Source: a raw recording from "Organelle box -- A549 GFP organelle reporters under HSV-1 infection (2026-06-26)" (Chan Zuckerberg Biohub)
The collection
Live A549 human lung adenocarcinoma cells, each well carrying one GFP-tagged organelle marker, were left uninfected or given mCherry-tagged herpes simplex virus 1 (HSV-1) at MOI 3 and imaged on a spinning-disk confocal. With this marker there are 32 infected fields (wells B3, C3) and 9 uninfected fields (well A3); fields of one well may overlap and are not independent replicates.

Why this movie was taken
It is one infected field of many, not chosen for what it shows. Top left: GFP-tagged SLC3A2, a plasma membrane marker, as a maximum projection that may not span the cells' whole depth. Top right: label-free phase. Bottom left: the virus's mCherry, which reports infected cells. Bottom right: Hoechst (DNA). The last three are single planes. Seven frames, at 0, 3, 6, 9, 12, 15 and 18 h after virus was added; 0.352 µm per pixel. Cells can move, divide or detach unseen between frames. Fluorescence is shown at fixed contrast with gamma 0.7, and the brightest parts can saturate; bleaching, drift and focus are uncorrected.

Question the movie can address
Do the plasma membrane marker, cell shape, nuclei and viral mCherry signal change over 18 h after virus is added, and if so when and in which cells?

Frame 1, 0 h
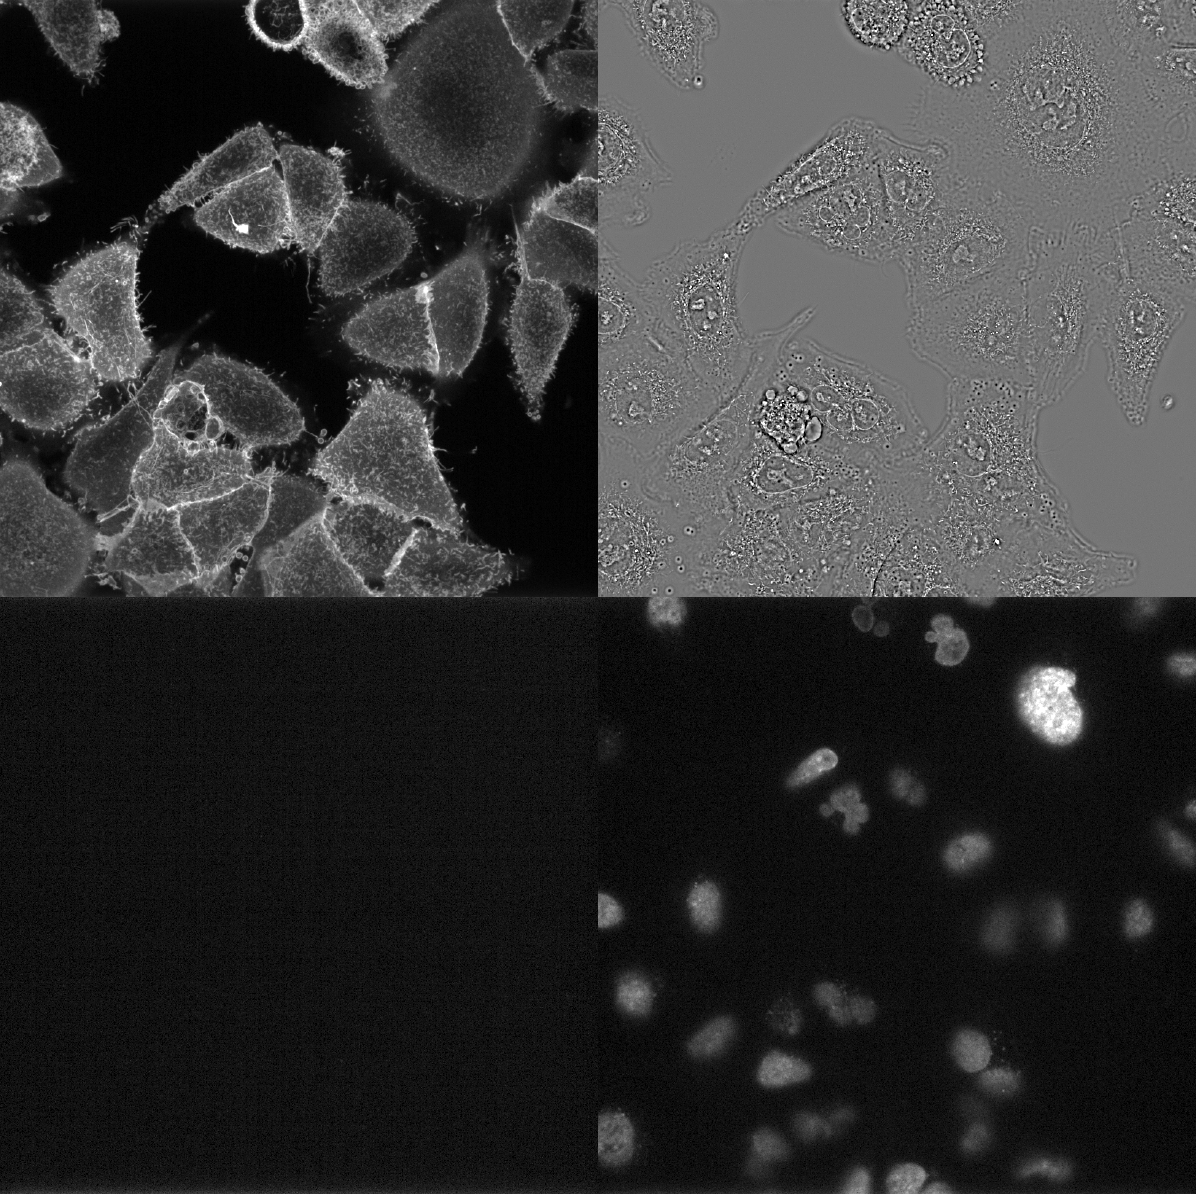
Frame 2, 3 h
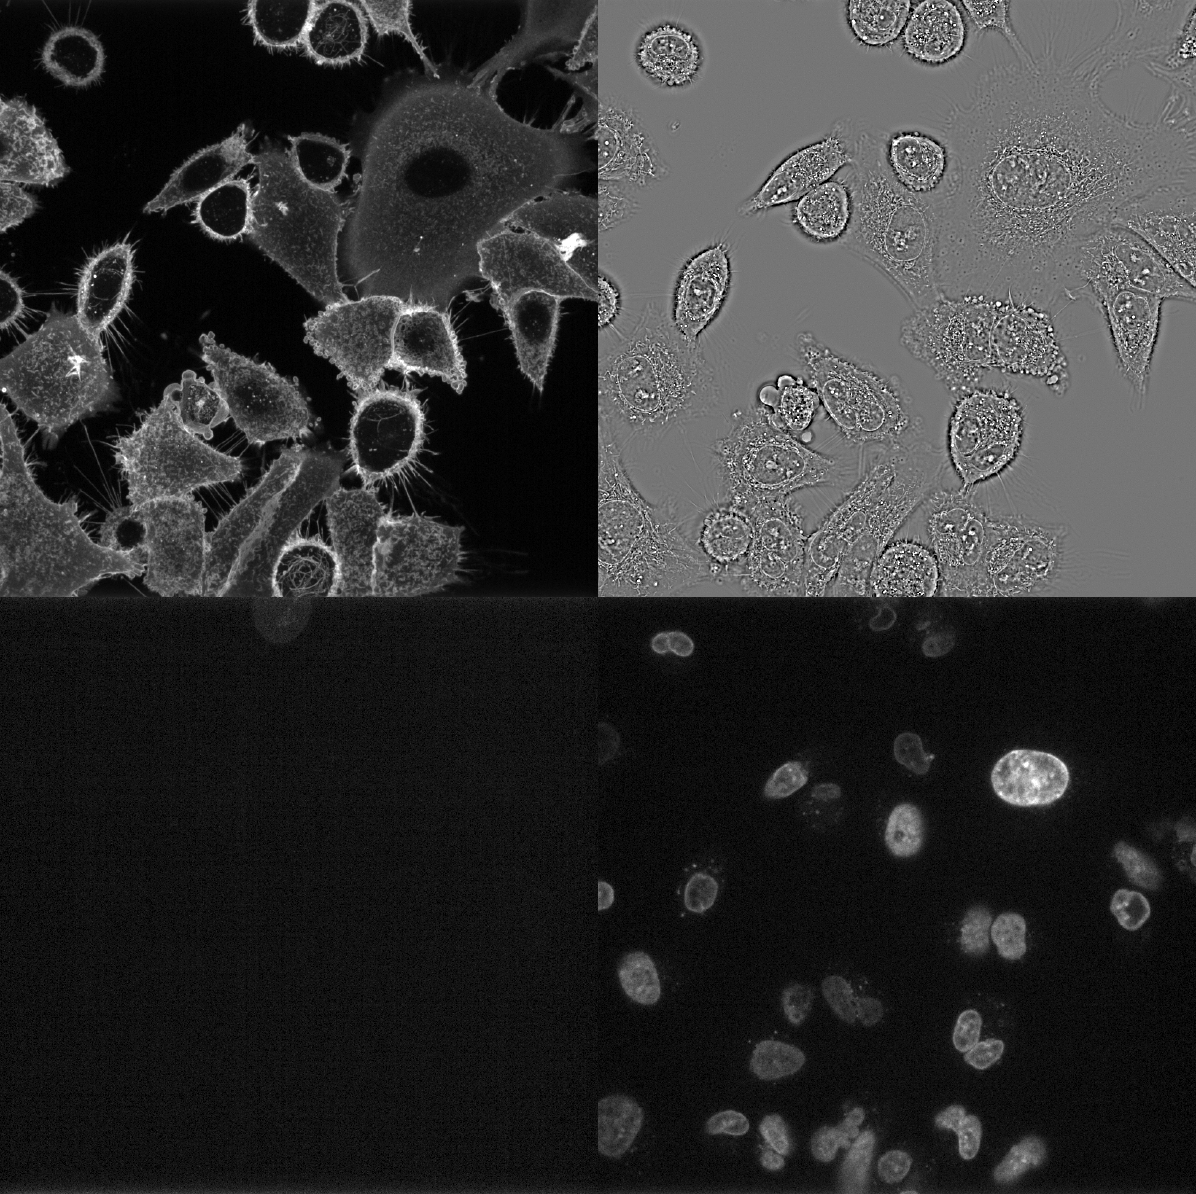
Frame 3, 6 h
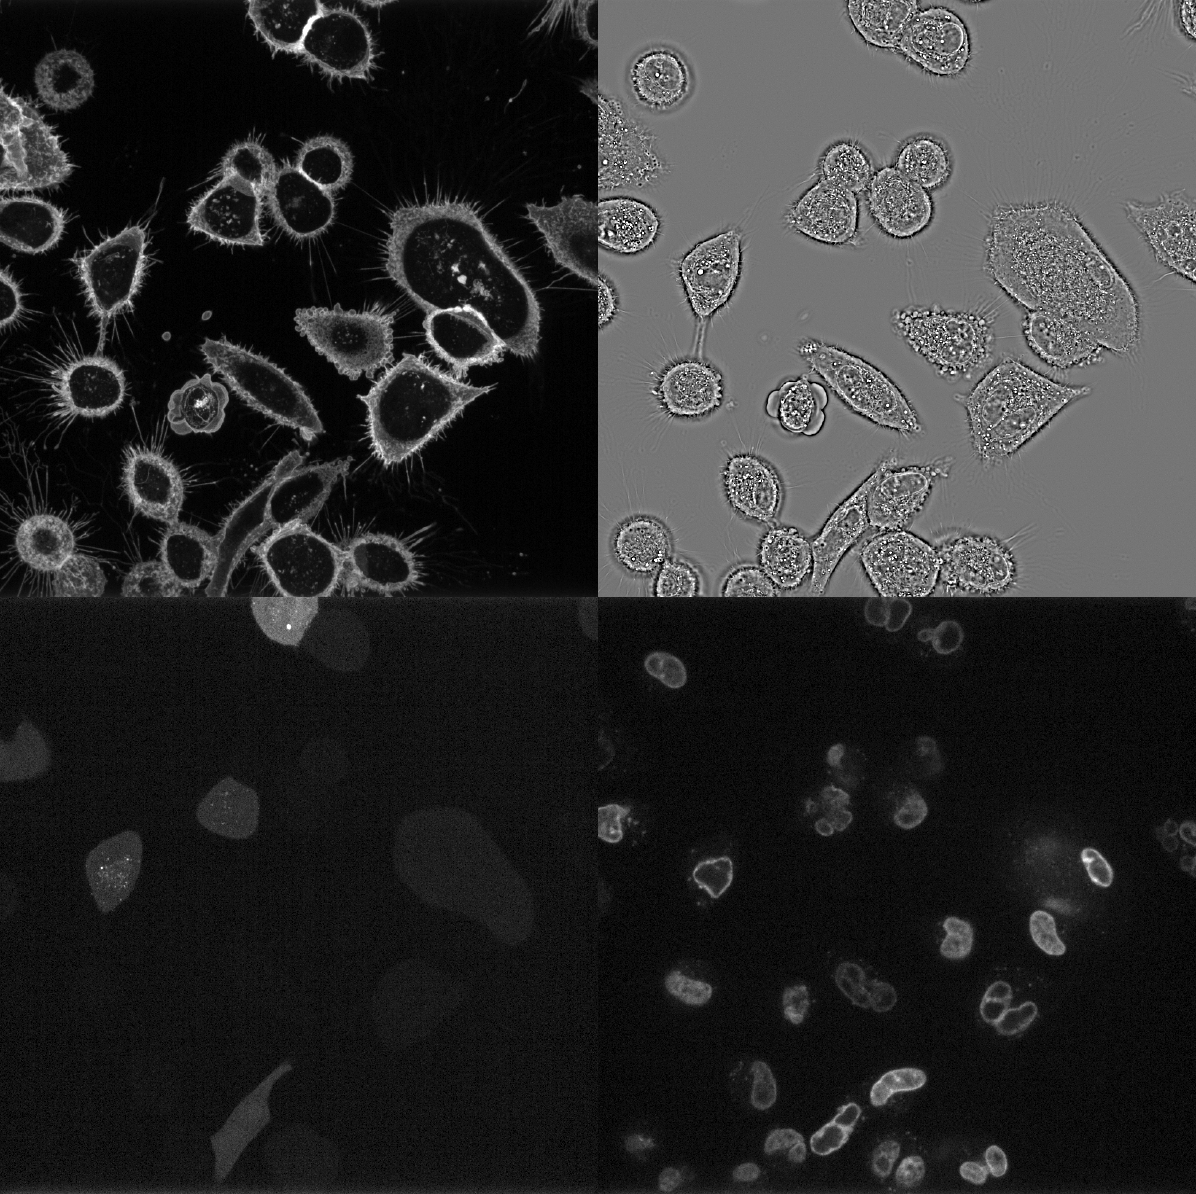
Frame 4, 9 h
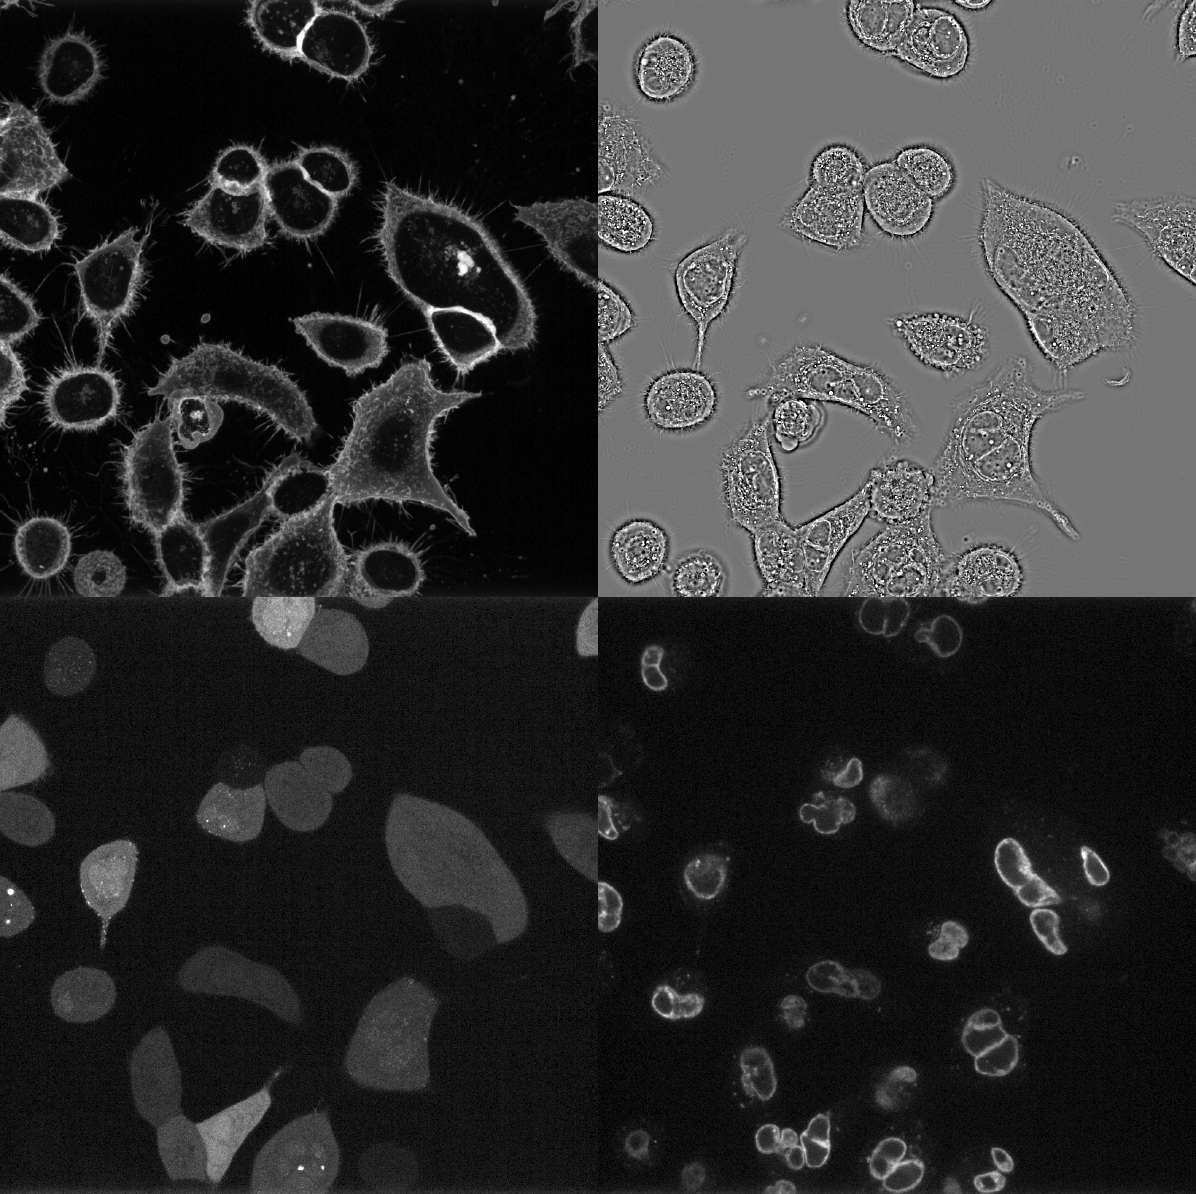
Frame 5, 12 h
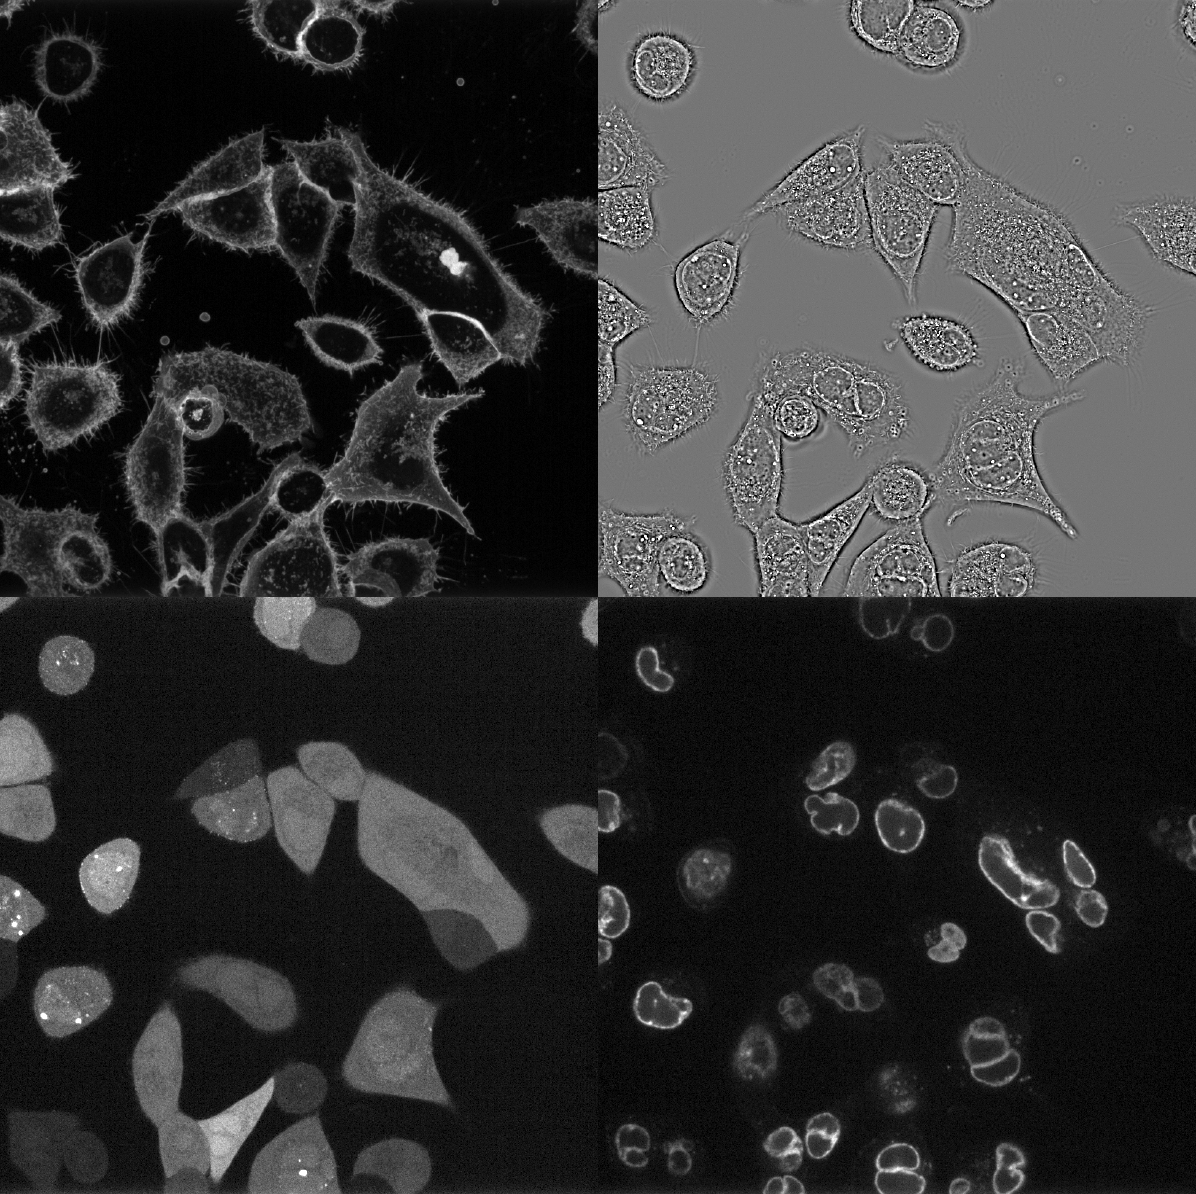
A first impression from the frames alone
Giant cell probably fuses with two neighbours between 3 and 6 h, before most of the field has clear viral reporter. Seen: at 3 h SLC3A2 borders separate the one-nucleus giant cell from two neighbours. At 6 h one oval outline fills the site, with even, faint mCherry. By 12 h three separate nuclei, one huge and two of normal size, lie inside that outline. Known: HSV-1 entry glycoproteins can fuse cells, and CD98 heavy chain (SLC3A2) was earlier named fusion regulatory protein 1 for its link to virus-induced fusion. Inference: fusion so early could come from incoming virions or the first-made glycoproteins, and extra tagged SLC3A2 might favour it. The merger fell between frames, and departure of neighbours plus nuclei moving into focus is not fully excluded.

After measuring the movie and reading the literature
Giant herpes-infected cell probably fuses with two neighbours
Once in the four infected fields examined, between 3 and 6 hours after herpes virus was added, an unusually large lung cancer cell and two ordinary neighbours were replaced by what looks like a single three-nucleus cell, very probably by cell fusion, a familiar herpes effect; that the virus caused it is inferred, not tested.

First, what is missing. This is one event, in one of four infected fields (two wells) and none of two uninfected fields. The merger fell between two frames, and no z-stack, inhibitor or second marker was available. That the virus caused it is therefore inferred from known biology, not shown.

At 3 h a very large, flat A549 cell has one huge nucleus (563 um2). To its lower right lie two ordinary cells with one nucleus each (200 and 181 um2). Bright plasma membrane borders, about three to four times the level beside them, part the giant from the upper neighbour and the neighbours from each other. At 6 h both borders are gone and one outline fills the site. Viral mCherry beside the three nuclear sites is 0.021, 0.021 and 0.023, while a smaller cell pressed against them has 0.001 and keeps its border to 18 h. That unfused contact shows the measurement can tell cells apart. Similar mCherry is rarely a coincidence: among other near pairs in the four fields, 0 of 17 at 6 h and 1 of 34 at 9 h match within 10%. From 12 h, three nuclei, one giant and two of normal size, share the outline.

Some measurements weaken this. The second small nucleus is not visible inside until 9 h. The three mCherry readings differ by up to 23% at 9 h, and late on, one small nucleus lacks the mCherry enrichment of the other two. A bright vesicle mass spoils the border test along some lines. Single-plane mCherry and Hoechst, and a projection that may omit flat membrane above or below, could hide overlap. They would not readily erase the upright borders, since a neighbouring one stays bright in the same frames. Departure of the neighbours is unlikely, as the other nearby cells are accounted for and the giant showed no extra nuclei at 0 or 3 h. I put fusion at about 85%.

'Early' is fair: mCherry covers none of the cell footprint at 3 h and 38% at 6 h. But the merged cell is positive by 6 h, so newly made viral glycoproteins suffice. Virion-driven fusion began within 30-45 minutes in a specialised strain (PMC1779275); here borders were intact at 3 h, and the strain is unstated. A role for tagged SLC3A2 is untested, and many tagged contacts never fuse.

HSV-1 syncytium formation is well known (PMC3177890). What remains is one early example worth checking in the archive's 3D stacks.

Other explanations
(1) Unfused overlap, or cells inside or under the giant cell: about 7%. For: mCherry and Hoechst are single planes, the GFP projection may miss membrane lying flat above or below, mCherry differs by up to 23% between sites at 9 h, and one small nucleus lacks late mCherry enrichment. Against: no ring round either small nucleus, no step in mCherry to 12 h, one outline to 18 h. 
(2) Neighbours left and the giant cell held hidden nuclei: about 5%. For: all four infected fields retract in this window (main footprint 0.58 to 0.34), so cells move. Against: phase and Hoechst show one nucleus in a thin cell at 0 and 3 h, and nearby cells are accounted for. 
(3) Division or fragmentation of the giant nucleus: about 2%. Against: it persists at full size beside the two small ones. 
(4) Given fusion, spontaneous A549 fusion unrelated to virus: perhaps 5-10%; 0 of 2 uninfected fields is weak evidence against. 
(5) Given fusion, incoming virions rather than new glycoprotein: about 10-15%; no inhibitor test possible. 
(6) Promotion by tagged SLC3A2: no evidence; many contacts between tagged cells stay separate to 18 h and no other marker is available here.

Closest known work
Nearest: PMC3177890 (opened): HSV-1 glycoproteins on infected cells fuse them with neighbours, making syncytia. Same phenomenon; differs in cells and in not following one event. What is left as new is only an anecdote: one event in A549, timed to 3-6 h, with a giant cell. 
PMC1779275 (opened): ANG path virions fuse CHO-nectin-2 cells from without at 30-45 min to 3 h under cycloheximide; different strain and cells, MOI 50, earlier timing. 
PMC10892784 (opened): syncytia and fusion from without in strain ANG depend on gB changes; no A549 live imaging or SLC3A2 in the passages read. 
PMC10562705 (opened): review; CD98hc was described in 1992 as fusion regulatory protein 1 in Newcastle disease virus fusion, and in HSV-1 infection acts in release of perinuclear virions. The passages read do not tie it to HSV-1 cell-cell fusion. 
PMC8472851 (not opened, abstract): review of HSV-1 glycoproteins in membrane fusion.

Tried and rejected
Tests that could not be run: imaging within the 3-6 h gap, z-stacks, two-colour mixing, block of protein synthesis, other organelle markers. 
Phase-correlation drift: unreliable from 0 to 6 h, so identities rest on neighbour geometry. 
Hoechst integral as DNA-content match: rejected because plane, focus and chromatin pattern change; areas used, though some masks merge. 
Long-axis mCherry profiles at 12 and 18 h are not flat (0.19-0.31 inside at 12 h; 0.42-0.72 at 18 h), dipping near the vesicle mass at 12 h and crossing brighter nuclei at 18 h; only 6 and 9 h are used as flat. 
field_C_3_7 left edge: shared mCherry over two nuclei at 6-9 h looked like a second fusion, but there is a dip at 6 h (0.036 against 0.051-0.065), and by 12 h the lower part reads about 0.03 against 0.25-0.33 above, with an SLC3A2 border; not counted. 
field_B_3_0 top chain: mCherry converges but borders stay; not counted. 
Two-lobed nucleus in field_A_3_2 is present at 0 h. 
In the chance-match test, 'near' means centres under 85 px, not proven contact.

